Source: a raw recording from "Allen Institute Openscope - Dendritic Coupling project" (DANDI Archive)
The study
Awake, head-fixed mice, free to run on a wheel, are habituated to Gabor-patch sequences and natural movies whose patterns are violated in later sessions. The collection was made to test whether coupling between apical dendrites and somata depends on how well visual input matches predictions.

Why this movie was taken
It is one recording of many, not chosen for its content, and has no violations. Male mouse 661749 (Cux2-CreERT2;Camk2a-tTA;Ai93, 85 days old) expresses GCaMP6f in layer 2/3 pyramidal neurons; brightening reports calcium rises with activity. Lateromedial visual area, two-photon, two planes at once. Left: nominal 55 µm, aimed at apical dendrites (may include upper somata). Right: nominal 175 µm, aimed at cell bodies. A bright cell can ghost at the same spot in the other panel. Blank screen 0 to 9.8 s, then 'fixed' Gabor sequences to 50.1 s (four 0.3 s images plus 0.3 s blank, every 1.5 s). Running in successive 2.5 s bins from 0 s: 3, 29, 30, 8, 15, 6 cm/s, then 0 from 15 s on. The authors motion-corrected and denoised the data; three raw frames (9.5 Hz) are averaged per frame, about 0.32 s, so single images are barely resolved. Panels are trimmed and shrunk, with separate fixed contrast, gamma 0.7. Scale not recorded; the picture may be rotated or mirrored.

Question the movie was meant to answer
How does calcium activity at each depth behave over time, and does it relate to the visual stimulus, to running, or to activity in the other plane?

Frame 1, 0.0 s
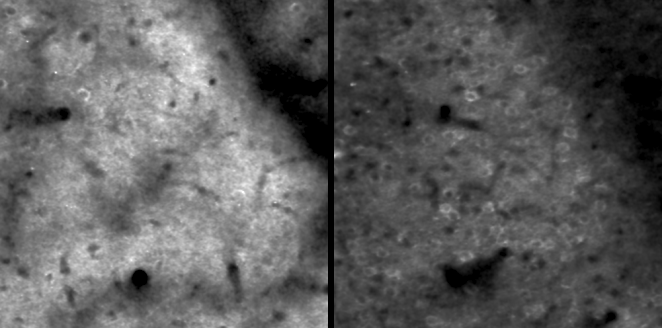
Layer 2/3 pyramidal neurons of the lateromedial visual area are filmed here at two depths of one column of tissue. Their somata integrate mainly feedforward and local input. Their apical dendrites climb to layer 1, where, from other work, feedback from higher areas and neuromodulatory input arrive. Spikes and dendritic events admit calcium, which GCaMP6f reports with a fast rise and a decay of several hundred milliseconds. The experiment asks whether the two compartments rise together as the screen goes from blank to predictable Gabor sequences and the mouse goes from running to rest.

In the deep plane, many somata appear as rings because the indicator fills cytoplasm but is largely excluded from the nucleus; a few are brighter than their neighbours. The shallow plane is mostly a fine, continuous haze of neuropil, the mingled dendrites and axons, with bright puncta and a few rings that could be upper somata or ghosts. Unlabelled blood vessels leave dark discs and streaks, and a broad dark band, probably a large surface vessel, also seems to shade the tissue beneath it.

The cortex is now facing a blank screen while the mouse barely moves. One frame cannot separate active cells from those with high resting fluorescence or expression, so this is only the baseline.

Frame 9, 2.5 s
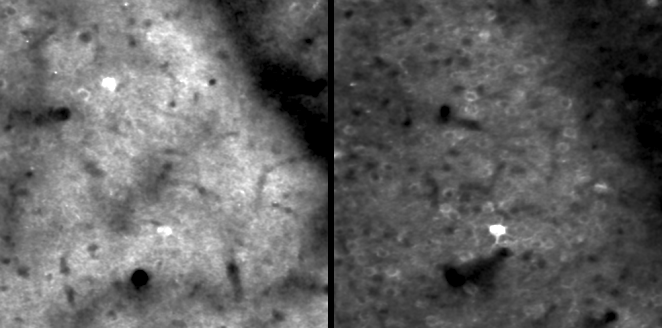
Single pyramidal neurons fire first, with no pattern on the screen, and then the whole local network begins to stir as the mouse starts to run. In the shallow plane, a cell that was indistinguishable from the neuropil lights up between 0.3 and 0.9 s and remains bright to 2.5 s. GCaMP6f decays within several hundred milliseconds, so it probably fired repeatedly. Its soma-like size and the lack of a matching deep signal suggest an upper layer 2 soma, so this plane does not report dendrites alone.

From 2.2 to 2.5 s the neuropil rises modestly in both planes together, by about 8% of the displayed signal and across nearly the whole field, while blood vessels stay dark. Many axons and dendrites are therefore taking up calcium at once. Within this rise a deep soma brightens strongly at 2.5 s, with a short process that is probably a proximal dendrite. The spot at the same place in the shallow plane is most likely its ghost. Several other deep cells brighten more modestly.

The timing fits the switch to fast running, so arousal is a plausible drive. In other work, noradrenergic axons in cortex surge as mice begin to walk (PMC5105162). The first cell's earlier onset needs another cause.

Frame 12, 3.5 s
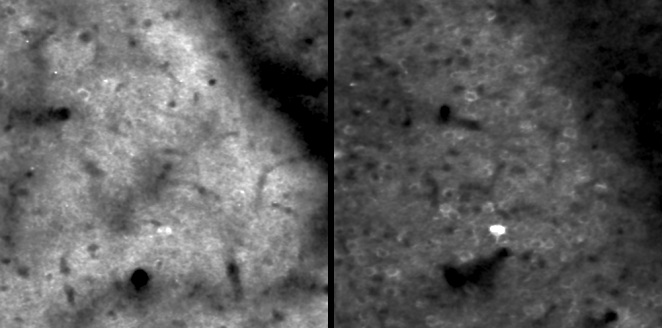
Layer 2/3 passes through a brief, network-wide surge at the start of running and then quiets, although the mouse keeps running. At 2.8 s the neuropil is up by about 9% of the displayed signal in the shallow plane and 12% in the deep one. Several deep somata brighten with it, including a smaller cell beside the shaded tissue. By 3.5 s both planes are nearly back to their earlier level. Vessels stay dark and the gain is uneven from place to place, so this looks like shared calcium activity rather than a change in illumination or focus. With a blank screen, arousal or the movement signal itself is the likeliest source; pupil size was not recorded.

The two strongest neurons decay more slowly. The shallow cell's calcium falls from 2.5 s, is about halfway down at 3.5 s and is still above its neighbours, so repeated spiking probably loaded it heavily.

The deep soma peaks near 2.8 s and still looks saturated at 3.5 s, but the process beneath it has dimmed, so calcium is probably falling there too. Its counterpart in the shallow plane swells and fades in step, as a ghost would, although timing alone cannot exclude a real dendrite.

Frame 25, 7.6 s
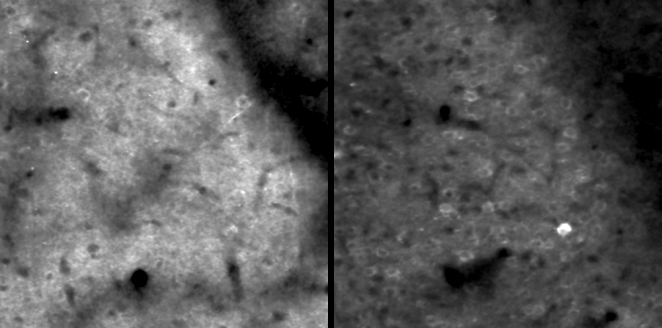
Activity stays sparse and passes from one layer 2/3 neuron to another, with a lull in the middle of fast running. The first deep soma falls sharply by 4.1 s and is near baseline by 4.7 s; its shallow counterpart vanishes in step, still best read as a ghost. Another deep cell beside the shaded tissue flares only around 4.1 s, a brief event. From 4.7 to 5.7 s few cells are active although the mouse runs at about 30 cm/s, further evidence that running alone does not drive this population.

By 6.9 s a shallow neuron beside the large vessel lights up as a ring with an adjoining process. With no deep match, it is probably an upper layer 2 soma with its dendrite. The soma fades by 7.6 s while the process stays visible, perhaps through slower clearance or separate input. A thin process farther along the vessel also brightens.

A deep soma, faintly raised from about 6.3 s, is intense by 7.6 s; its weak shallow match is probably a ghost. The screen is still blank, so this firing is not driven by the Gabor patterns.

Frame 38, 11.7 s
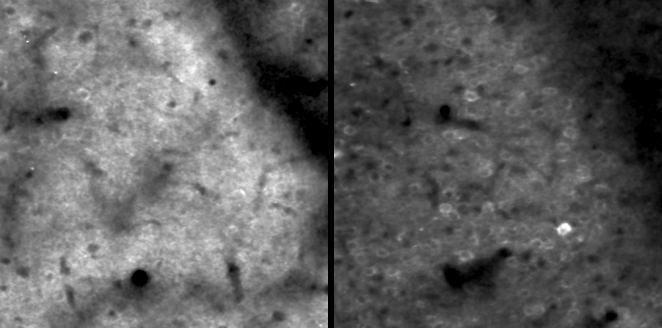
The onset of the Gabor sequences at about 9.8 s recruits no visible wave of activity: neither plane brightens beyond its ordinary fluctuations by 10.4 or 11.0 s. Layer 2/3 continues its one-cell-at-a-time firing.

The same deep soma dominates. Its calcium is saturated near 8.2 to 8.5 s, falls through 9.5 s and reaches a low at 10.4 s. It is already climbing again at 11.0 s and peaks at 11.7 s. That second burst begins before the sequence starting at about 11.3 s, so its onset did not drive it. A late Gabor of the first sequence could have contributed, but the cell also fired strongly to a blank screen. Its shallow counterpart peaks with the first burst and fades with it, consistent with a ghost.

The shallow process beside the large vessel brightens again at about 8.5 s, when the ring-shaped soma next to it also flares, and once more at 9.8 s, with little change in that soma. It is fading by 11.0 s. Repeated calcium entry therefore explains its long brightness better than slow clearance. The shared flare suggests that process and soma belong to one neuron, though the connection is not traced.

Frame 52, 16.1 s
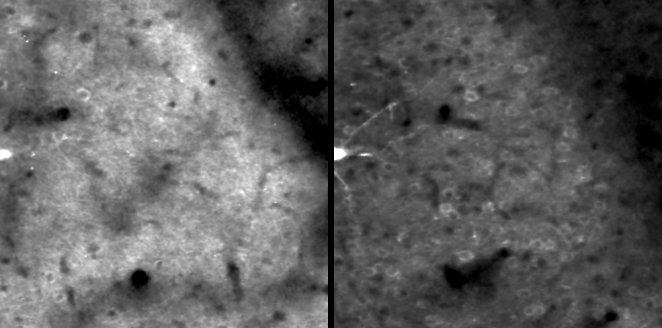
Layer 2/3 remains sparse, with one brief dendritic event and then a strong burst in a single deep neuron. The previously dominant deep soma has lost much of its calcium by 12.6 s, lingers above baseline to about 13.6 s and then clears. It does not reignite strongly after the sequences starting at about 12.8, 14.3 and 15.8 s, which leaves no sign that Gabor onsets drive it.

At 12.9 s a small branched process lights up in the shallow plane, stays bright at 13.2 s and is nearly gone by 13.9 s. It is probably a dendrite. Nothing brightens at the same spot below, but the dendrites of the deep neuron at the edge of the field brighten faintly at the same moment, and the neuropil of both planes rises by about 4%. Weak shared input is therefore as likely as an isolated local event.

Between 15.4 and 16.1 s that edge neuron, already moderately bright, surges along with several dendrites, probably as a spike burst invades its arbor. The shallow spot copies only the soma, so it is probably a ghost. A sequence has just begun and running has just stopped; either could contribute, but earlier sequences did not evoke this.

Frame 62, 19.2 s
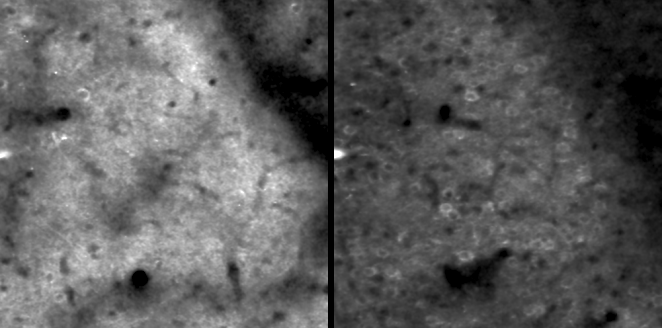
The deep neuron at the edge of the field fires a second burst soon after its first, which keeps its soma loaded with calcium. The branches lit at 16.1 s are mostly gone by 16.7 s, consistent with fast clearance from thin dendrites. At 17.3 to 17.7 s the signal around the soma, its short proximal process and its shallow ghost all rise again, then fall through 19.2 s. This second burst does not light the long dendrite that carried the first, so it was probably weaker or invaded the arbor less fully.

In those same frames a different set of nearby deep processes lights up, and most are gone by 18.0 s. Their layout differs from the first burst's arbor, so another neuron firing alongside is likelier than the same branches returning.

In the shallow plane, the branched process seen at 12.9 s flares again at 17.0 to 17.3 s, dims, and brightens once more at 19.2 s. Nothing matches it below, so it is probably a dendrite with repeated events of its own. Its flares fall at different phases of the Gabor sequence, so they are not clearly stimulus-locked. Rest brings no broad change.

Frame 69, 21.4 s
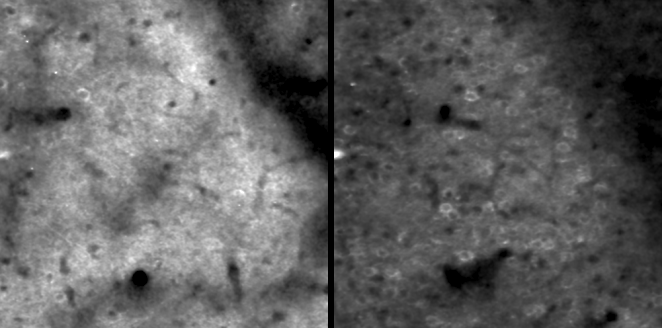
Layer 2/3 settles into a quiet stretch while the mouse rests, as the two sources of activity from the last interval wind down. The branched shallow dendrite stays bright to 19.5 s, dims by 19.9 s and merges with the neuropil by about 20.2 to 20.8 s. That decline fits GCaMP6f and calcium clearance after its last event, and the deep plane shows no matching change, so the source of its drive remains unknown.

The deep neuron at the edge of the field still looks saturated, but its weaker shallow ghost shrinks and dims gradually by 21.4 s. If the ghost tracks the soma, calcium is falling slowly, over seconds, which suggests firing that tapers off rather than stopping, above a high resting signal.

The sequence starting at about 20.3 s evokes no broad rise and does not reignite either structure. One deep soma beside the shaded tissue may be slightly brighter from 20.8 s, too weakly to call a response.

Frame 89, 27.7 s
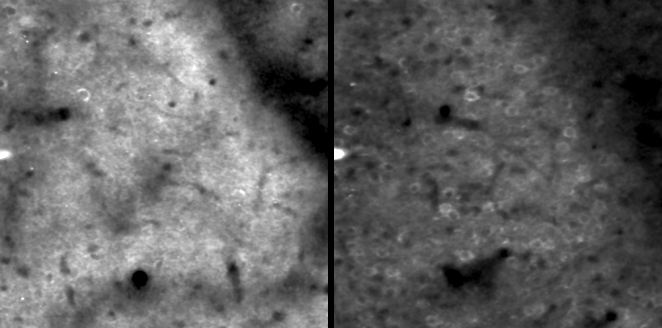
The deep neuron at the edge of the field bursts twice more, while the rest of layer 2/3 stays quiet. Its soma is at its lowest at 22.1 s, starts to rise at 22.4 s and saturates at 22.7 s, when its short proximal process and its long dendrite brighten too. The dendrites have largely cleared by 23.3 s and the soma declines until 25.5 s. A second burst saturates it by 26.2 s, again with both dendrites, and everything is fading by 27.7 s. Each burst thus invades the arbor, and the thin branches clear well before the soma. Its shallow counterpart rises and falls in step, as a ghost would.

The mouse has been still throughout, so running is not needed. The first burst begins about 0.6 to 0.9 s into the sequence that started near 21.8 s, and ahead of the onset at 23.3 s. The second comes close to the onset at 26.3 s. Such different phases argue against a response to sequence onset.

A separate short deep process near this soma flares from 25.8 to 26.5 s, starting slightly before the soma's second burst. Its parent cell is uncertain. No clear shallow dendritic event accompanies the bursts.

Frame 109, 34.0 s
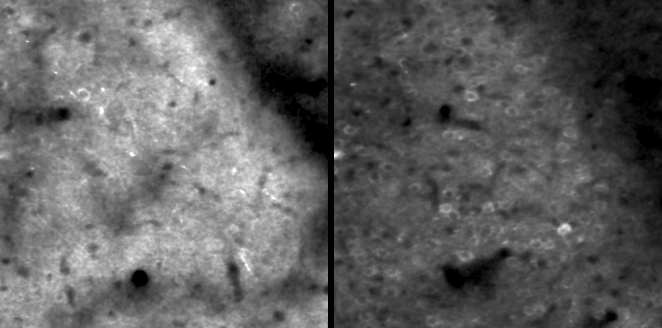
Layer 2/3 switches from one-cell bursts to a scattered dendritic event in the shallow plane. The deep neuron at the edge of the field winds down first, and the branched shallow dendrite that was active around 13 to 19 s fires briefly again near 30.9 s.

The deep soma that burst on the blank screen and again near 11.7 s then surges once more. It rises between 31.5 and 31.8 s, is still saturated at 33.1 s and is falling by 34.0 s. This cell can therefore fire strongly to a blank screen and during Gabors, in running and at rest, which suggests internally generated bursts. Its shallow counterpart follows in step, probably a ghost. A second deep cell, beside a vessel, brightens briefly around 32 s.

At 34.0 s, several thin processes and puncta spread across the shallow plane are bright together; only a few puncta had appeared by 33.1 s. The deep plane shows no matching set, and the tissue has not visibly shifted, so these are probably dendrites or axons taking up calcium together. Shared input to layer 1 is one guess; branches of a few cells outside the deep plane could look similar.

The mouse is still. A sequence began at about 33.8 s, but earlier onsets evoked no such event.

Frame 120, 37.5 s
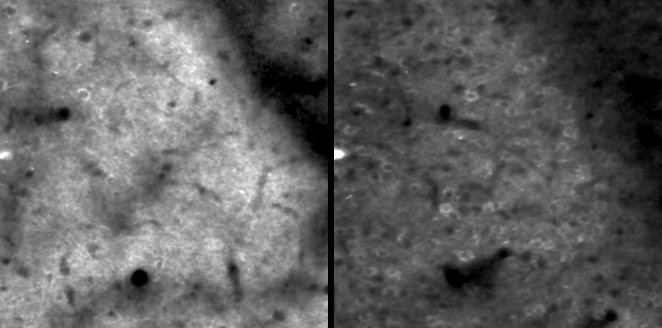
The scattered shallow event ends quickly, and layer 2/3 returns to firing one neuron at a time. Nearly all the bright shallow processes have sunk into the neuropil by 34.7 s, as expected after one brief calcium event rather than sustained drive. Meanwhile the deep soma that was fading approaches baseline, and another deep soma flares at 34.7 s and is back near baseline by 35.3 s, probably a short spike burst.

The deep neuron at the edge of the field then bursts again. Between 35.9 and 36.3 s its soma saturates as its short proximal process and its long dendrite brighten. The long dendrite is nearly gone by 36.9 s and the short one by 37.5 s, while the soma stays bright, repeating the faster dendritic clearance. The shallow spot follows the soma, probably a ghost.

At 37.5 s the same neighbouring deep processes that lit at 17.3 to 17.7 s brighten again, more weakly. The edge soma is falling and does not fire a new burst with them, so they more likely belong to another neuron.

The mouse is still. This burst begins 0.6 to 1 s into a sequence, close to the phase of the burst at 22.7 s but unlike those near 15.8 and 26.2 s, so its timing remains irregular.

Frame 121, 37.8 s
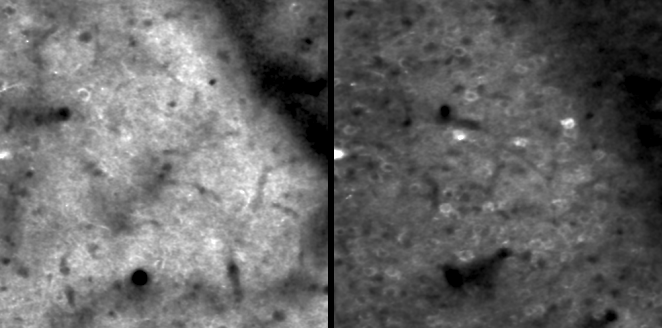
The whole local network switches on within about a third of a second, ending the one-cell-at-a-time pattern. The neuropil jumps in both planes together, by about 12% of the displayed signal and across virtually the whole field, so a dense mesh of axons and dendrites is taking up calcium at once. Blood vessels stay dark, the tissue does not shift and the gain is uneven, which argues against a change in light or focus. The ghosting seen from single cells is far too weak for one plane to be copying the other.

Against this background three separated deep neurons brighten most: one beside a vessel, one beside the shaded tissue and one between them. The vessel-side cell already has a faint soma-sized match in the shallow plane, probably its ghost. A thin shallow process near the edge of the field also brightens clearly.

The mouse is still, so running does not explain it. A spontaneous rise in arousal is a plausible cause: in other work, noradrenergic and cholinergic axons fluctuate with pupil size even in motionless mice (PMC5105162). The rise comes about 1 s into the sequence that began near 36.8 s, but earlier sequences evoked nothing like it.

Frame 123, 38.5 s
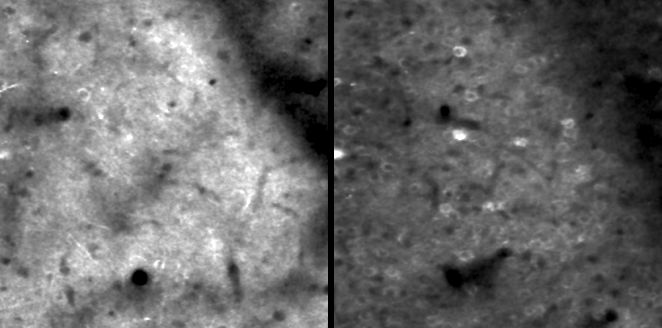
The network-wide rise reaches its height while individual neurons inside it follow separate courses. By 38.5 s the neuropil stands about 17% above its earlier displayed level in the shallow plane and 14% in the deep one, after nearly a second of growth. The shallow tissue glows in patches and short processes rather than evenly, as expected if many dendrites and axons are recruited at different strengths.

The trio's bursts are unequal. The cell near the shade is still bright at 38.1 s but about halfway back to baseline by 38.5 s. The vessel-side cell peaks at 38.1 s and then shrinks, while the one between them holds steady. The vessel-side cell's shallow spot peaks with it, probably its ghost. By 38.5 s another deep soma, farther away, lights up as a ring.

The peak falls about 0.2 s into the sequence that began near 38.3 s, so a visual contribution is possible. The rise itself began before that onset, however, so an internal change of state is the better explanation for the start of this episode. The earlier scattered shallow event at 34.0 s was much narrower: it involved selected processes and barely moved the neuropil.

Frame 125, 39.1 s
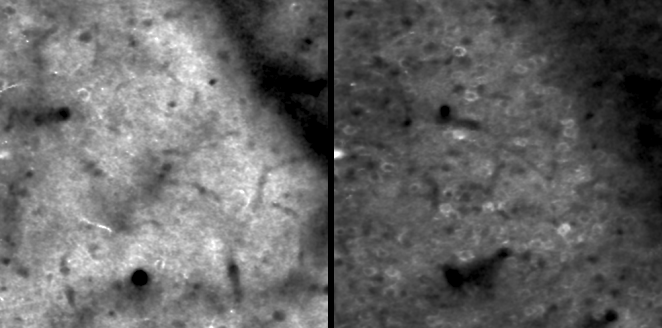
The network-wide calcium begins to subside, but layer 2/3 stays more active than before the surge. By 39.1 s the neuropil in both planes is still about 10% above its earlier displayed level, so input has weakened without stopping. The vessel-side deep neuron dims through 38.8 s and is much weaker by 39.1 s, and the more distant ring-shaped soma fades a little later, so each probably fired a burst of its own length. The edge neuron is shrinking but still bright.

Between 38.8 and 39.1 s, a shallow process lights up along a short, slightly curved stretch, probably a dendrite. At the same time a deep soma far to its side brightens. This soma is the one that burst on the blank screen and again near 11.7 and 32 s, now responding more weakly. Neither signal has a match in the other plane, and with the whole network still raised, their simultaneity does not link them.

Both rise about 0.8 s into the sequence that began near 38.3 s, in a resting mouse. A late Gabor could contribute, but one occurrence cannot separate that from spontaneous firing.

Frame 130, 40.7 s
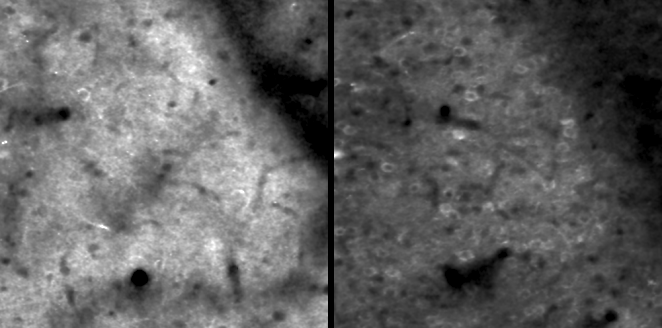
Layer 2/3 stays in a raised state and fires another small group of neurons within it. Between 39.1 and 39.4 s the vessel-side deep neuron surges back to saturation while a ring-shaped soma, a blurrier neighbour and two bodies nearer the edge of the field brighten. They fade unequally from about 40.0 s. The vessel-side cell has a clear shallow counterpart that tracks it like a ghost. The neuropil remains about 10% above its earlier displayed level in the shallow plane and somewhat less in the deep one by 40.0 s.

The vessel-side cell's two bursts (37.8 and 39.4 s) each came 1 to 1.1 s into successive sequences, around the fourth Gabor, in a resting mouse. That hints at visual timing now that the network is aroused, but two bursts cannot establish it.

The curved shallow dendrite fades after 39.4 s, then brightens again by 40.7 s as the deep group declines. Its two events come about 0.8 to 0.9 s into successive sequences, so it too may be following the Gabors. No deep soma brightens with it both times, so its drive is not visible here.

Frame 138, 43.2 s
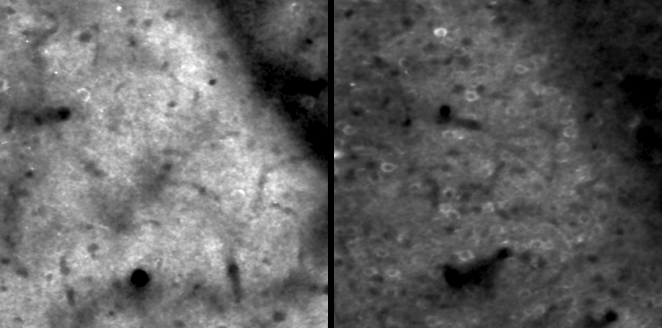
Layer 2/3 settles out of its network-wide surge, and its neuropil now begins to follow the Gabor sequences. After the group bursts fade, the neuropil in one part of the field, strongest in the shallow plane but visible in both, peaks near 41.6 s and again near 43.2 s, about 0.3 to 0.4 s after sequence onsets. Light from the screen is an unlikely cause, because dark vessels barely change and most earlier sequences brought nothing similar. An aroused cortex responding to patterns it had ignored is a reasonable reading, though two cycles are few.

Individual neurons keep other timings. The cell near the shade fires again at 40.7 to 41.0 s, its second burst since 37.8 s. A ring-shaped soma that joined the group at 39.4 s fires again at 42.6 s, just before the onset at about 42.8 s. A different soma, farther away, then rises from 42.9 s and is strong by 43.2 s.

A shallow punctum brightens in step with that last cell, clearly displaced from its matching position, so a simple ghost fits poorly. It could be an obliquely running dendrite of the same cell, but the connection is untraced and could be coincidence.

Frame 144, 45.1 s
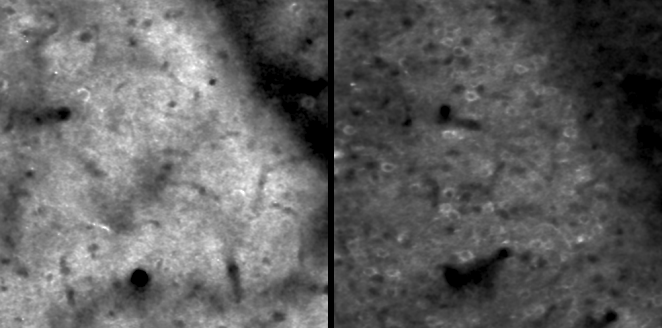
Layer 2/3 relays brief bursts between deep neurons while its neuropil keeps time with the Gabors. The neuropil in the responsive part of the field rises again near 44.4 s, just after the sequence onset at about 44.3 s, having done the same early in the three preceding sequences. Shared visual drive is now the best explanation, although the mouse is still and most sequences before 38 s evoked nothing like this.

The far deep soma loses most of its calcium by 43.8 s. A neighbouring soma, touching its lower side, then flares at 44.4 s, so two adjacent cells fire in turn rather than one cell twice. The displaced shallow punctum fades with the first soma and does not return with the neighbour, which fits its belonging to the first cell, though this remains untraced. Two other deep somata brighten briefly at 43.8 to 44.1 s. One is the ring that fired at 42.6 s, again late in its sequence.

The curved shallow dendrite seen at 39.1 and 40.7 s brightens weakly at 43.5 to 43.8 s and strongly at 45.1 s. All four events fall roughly 0.8 to 1 s into a sequence. That repetition suggests visual timing in this dendrite, opposite in phase to the neuropil.

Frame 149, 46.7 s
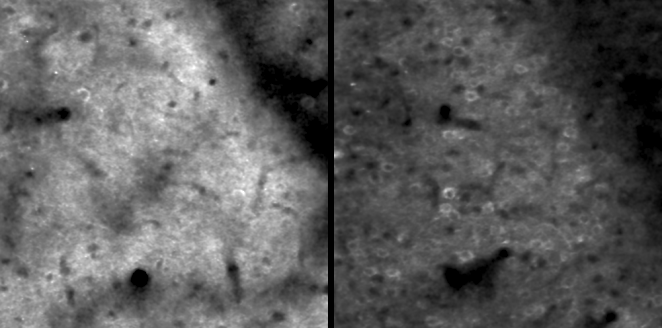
Layer 2/3 keeps handing activity from one deep neuron to the next while its neuropil still answers each Gabor sequence. The responsive neuropil rises again at 46.0 s, about 0.2 s after the onset at 45.8 s and in both planes. The deep soma that flared at 44.4 s fires again at 46.0 s, also shortly after onset, and fades by 46.3 s. Two bursts are few, but they match the neuropil's phase, so this cell may share its drive.

Other neurons do not follow. A small soma brightens at 45.4 s and dims by 45.7 s, and another rises from 46.3 s and is brightest at 46.7 s, probably a spike burst timed later in the sequence. Such staggered somatic timing beneath a regular neuropil rhythm is what one expects if each neuron responds selectively while the neuropil sums the input of many.

The curved shallow dendrite stays bright at 45.4 s and is nearly gone by 45.7 s, as one brief calcium event would be. It does not flare around the third Gabor of the sequence begun at about 45.8 s, so if it follows the stimulus, it does so unreliably.

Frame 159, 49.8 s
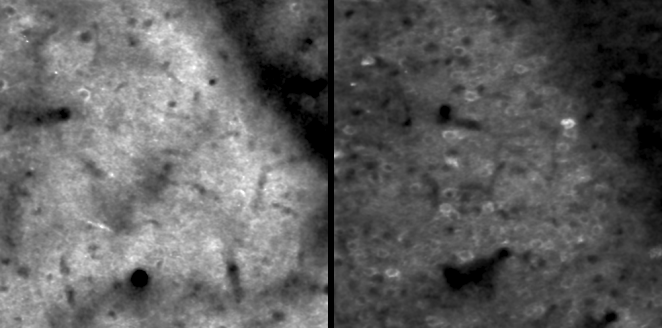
Layer 2/3 still follows the Gabors through its neuropil, though more weakly, while a few neurons fire at other moments. The responsive neuropil peaks near 47.6 and 48.9 s, again within about 0.3 s of sequence onsets. With these, every sequence since about 38.3 s has been answered early in its cycle, against no consistent response before. Neuropil elsewhere has returned to its earlier level, so visual timing outlasts the network-wide surge.

Two separated deep somata flare at 47.6 s and have largely cleared by 48.2 s; one is the distant ring that fired at 38.5 s. A different soma brightens at 49.2 s and is dimming by 49.8 s, when three widely spaced deep cells have become bright. One of these is the cell near the shade, in its third burst (after 37.8 and 41.0 s), each beginning about 0.9 to 1 s into a sequence.

The curved shallow dendrite fires again at 49.8 s, its fifth event, also about 1 s into a sequence. A punctum brightens as well. Neither lies over an active deep soma, so they are probably dendritic. A late Gabor could be driving both the dendrite and the cell near the shade, but each skips several sequences, and shared timing does not show that they are coupled.

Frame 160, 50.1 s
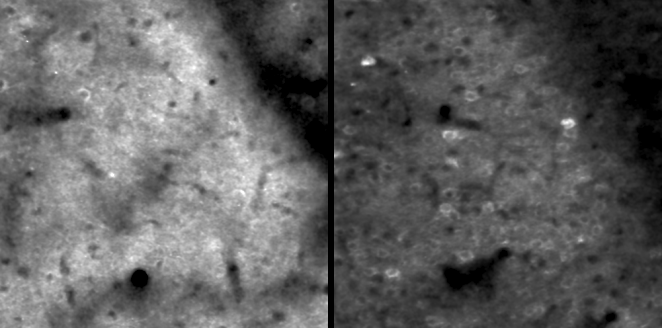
Layer 2/3 ends the recording with its latest joint firing already splitting into separate time courses. In the deep plane, the upper-edge neuron brightens further and a ring-shaped soma beside the small vessel starts to rise, while the cell just below it dims slightly and the one near the shaded tissue stays bright. Staggered bursts explain this better than one synchronous volley.

The curved shallow dendrite is almost lost in the neuropil within a third of a second, whereas the punctum brightens slightly. Nearby rings and vessels look unchanged, so a brief dendritic calcium event that cleared quickly is likelier than a focal shift. The opposite changes suggest separate dendritic sources.

These changes span the fourth Gabor and the following blank in a resting mouse. Across the movie, single cells burst sparsely and few follow running or the sequences. The neuropil tells a different story: it surges in both planes at running onset and again at 37.8 s without running, and only afterwards rises early in each sequence. The two planes therefore share their overall level of activity, even though individual dendrites could not be tied to individual somata.

